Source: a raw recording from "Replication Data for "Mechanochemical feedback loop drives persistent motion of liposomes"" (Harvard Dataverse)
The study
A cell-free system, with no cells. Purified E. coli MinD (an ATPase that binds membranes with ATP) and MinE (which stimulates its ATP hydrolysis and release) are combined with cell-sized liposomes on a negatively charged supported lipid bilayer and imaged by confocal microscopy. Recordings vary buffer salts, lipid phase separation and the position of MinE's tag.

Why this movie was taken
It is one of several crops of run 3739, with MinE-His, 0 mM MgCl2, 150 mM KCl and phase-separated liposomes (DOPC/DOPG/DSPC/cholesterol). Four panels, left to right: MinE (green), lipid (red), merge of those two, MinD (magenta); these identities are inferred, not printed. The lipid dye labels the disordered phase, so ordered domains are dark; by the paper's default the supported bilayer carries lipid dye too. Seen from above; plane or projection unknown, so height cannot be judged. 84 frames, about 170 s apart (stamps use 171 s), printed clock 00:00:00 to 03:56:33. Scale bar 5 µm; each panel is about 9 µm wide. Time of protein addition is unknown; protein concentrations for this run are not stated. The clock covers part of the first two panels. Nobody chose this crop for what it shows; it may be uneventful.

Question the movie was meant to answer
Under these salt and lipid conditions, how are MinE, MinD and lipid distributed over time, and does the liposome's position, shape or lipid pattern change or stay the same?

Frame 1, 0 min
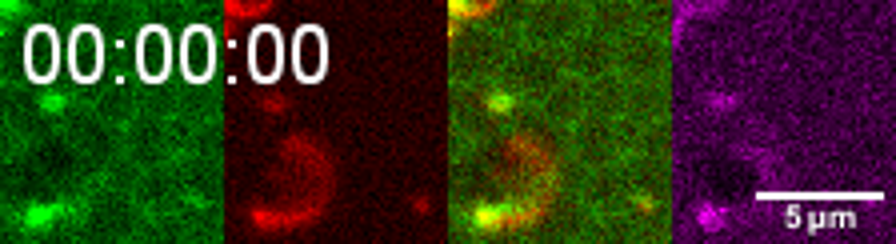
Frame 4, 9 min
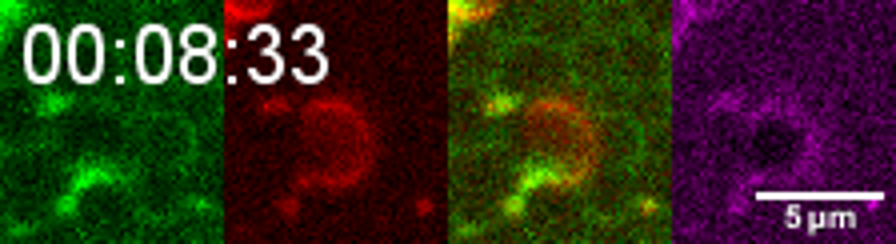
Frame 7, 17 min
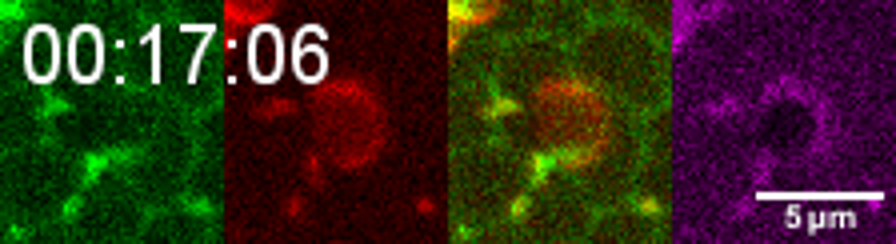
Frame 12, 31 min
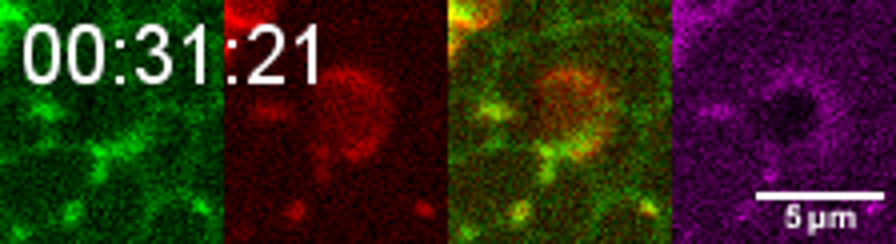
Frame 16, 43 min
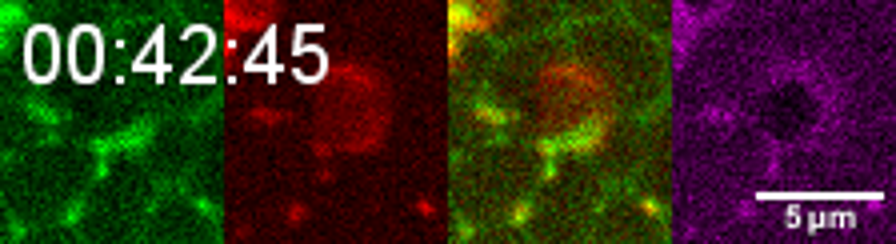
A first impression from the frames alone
The liposome keeps moving away from its MinE-rich side, and its path appears to bend as that side turns. Frames: in the early run MinE sits behind the liposome and the liposome moves directly away from it. During the later creep the MinE band shifts along the rear edge and then up one flank. The heading turns in the same sense, from the initial diagonal to roughly perpendicular, with a slight late displacement of the lipid disc away from the MinE flank. At frame 1 the dye-poor opening of the crescent lies well off the direction of the next step, while the MinE patch is already behind, so MinE predicts the initial heading better than the lipid domain does. Inference: an asymmetric protein contact (MinE behind, MinD ahead) could set a polarity that biases adhesion or tension. MinE could equally be a marker left on lagging membrane. The later displacements are small, and one liposome does not give statistics.

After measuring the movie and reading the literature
MinE trails moving liposomes; steering not shown
A membrane bubble crept across a Min-protein-coated surface with MinE on its rear half in 12 of 12 time windows, but its path did not turn as the MinE side turned, and nothing here shows that MinE steers it.

What failed comes first. The reader proposed that the liposome moves directly away from its MinE-rich side and that its path bends as that side turns. Successive headings show no steady turn, while MinE rotates steadily. MinE is within 45 deg of the rear in only 7 of 12 windows, and it beats the lipid pattern as a predictor in the first interval only. The control that would test cause, a movie without MinE or ATP, was not on offer.

What holds: the liposome travels 2.5 um in the first four intervals and 2.3 um from frame 6 to the end, well above the 0.15 um wander of fixed spots. MinE is on the rear half in 12 of 12 windows. The frame-1 patch, though, is bright in lipid and MinD as well, so it is a membrane clump, and parts of it remain as trail. The late creep is 5-6 nm/min. Its direction is unresolved, because footprint and lipid centroids disagree; the lipid one would favour the reader but is biased by a rotating lipid pattern.

Among five other movies, rear MinE exceeds a circular-shift null in two (3739-2, 43 of 43 frames; 3838-1, 99% of 83) and weakly in a third at bilayer level (3739-5, 47 of 47 frames, 2.6% of shifts as extreme). In 3739-5 it is not significant in the upper planes, and in the first two not inside the inner ring. In 3838-4 it does not exceed the null, and the fifth was only viewed. So it is an edge and bilayer signal. MinD leads in 3739-2 but not in 3739-5.

Timing does not settle cause. MinE alignment is best two frames after motion in 3838-1 (bootstrap 2-3), the same sign but unresolved in 3739-2, and without an interior peak in 3739-5. A passive trail would give this lag. In the main movie MinD aligns best before motion, which speaks against a pure marker.

Could processing make it? These are rendered movies with fixed or panel contrast, clipped bright objects and unknown plane in most. Saturated clumps, plane mixing of bilayer with liposome, and three-frame averaging can widen or shift angles; crops were selected around liposomes. They cannot create the early 2.5 um run, but could produce rear MinE from trail alone.

The nearest paper opened, PMC7986748, has MinDE-driven vesicle spreading and MinE behind MinD zones. The source's title already claims persistent liposome motion by mechanochemical feedback; I could not read it. MinE marking the trailing edge is my preferred account (about 0.5), inferred from alignment; steering is untested here.

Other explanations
(1) Feedback loop: MinD-rich front and MinE-rich rear bias adhesion or tension and propel the liposome, as the source title implies; about 0.3 for this crop, and it may be the general engine. For: rear MinE with front MinD in 3739-2; MinD leading motion in the main movie. Against: MinD ahead in only 1 of 2 other MinD-bearing movies measured; main-movie MinD turns from -8 to 187 deg while the heading does not follow. A cause acting within 1-2 frames (100-171 s each) would be missed. 
(2) Release from, or pulling by, lipid debris: the fast run leaves a lipid clump and slows from 233 to 17-25 nm/min; about 0.3 for the early run, may coexist. No control. 
(3) Lipid domain sets heading: lipid-bright side near the front in 9 of 12 main windows, but both are nearly fixed (permutation p 0.51), and in 3838-1 the lipid-bright side is behind (-0.60); about 0.1. 
(4) Artefact: drift and repeats excluded for the early run; a pattern-biased centroid is likely for the late creep.

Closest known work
PMC7986748 (passages opened) is the nearest paper I opened. Same: MinD/MinE on a supported bilayer with membrane compartments on top, mechanical work, spreading through adhesion, and the statement that MinE accumulates at the rear of propagating MinD zones. Differs: flat vesicles spreading, no travelling liposome and no heading test in the passages read. PMC6158289 (passages opened): MinDE waves give net transport of membrane-anchored molecules; cargo is protein, not a vesicle. PMC6823393 (not opened; abstract start): Min proteins made inside liposomes deform them. Source paper: not opened, title only. Left as possibly new: only the lag of MinE behind motion, in one liposome.

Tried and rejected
Disc fits to lipid jumped to clumps and internal vesicles. Threshold tracking lost 3838-4; a hand-guided retry tracked 147 of 158 frames, but the overlay shows circles offset from the body from about frame 73, which would fake rear MinE, so only f4-60 is used. First 3838-1 lag test crashed on gaps, redone. First 3739-5 test had the satellite vesicle in the outline; redone on the main body. Window permutation p-values ignore autocorrelation, so circular-shift nulls replace them in the claims. Positive check: the same angle measure finds strong rear MinE in 3739-2 and 3838-1.

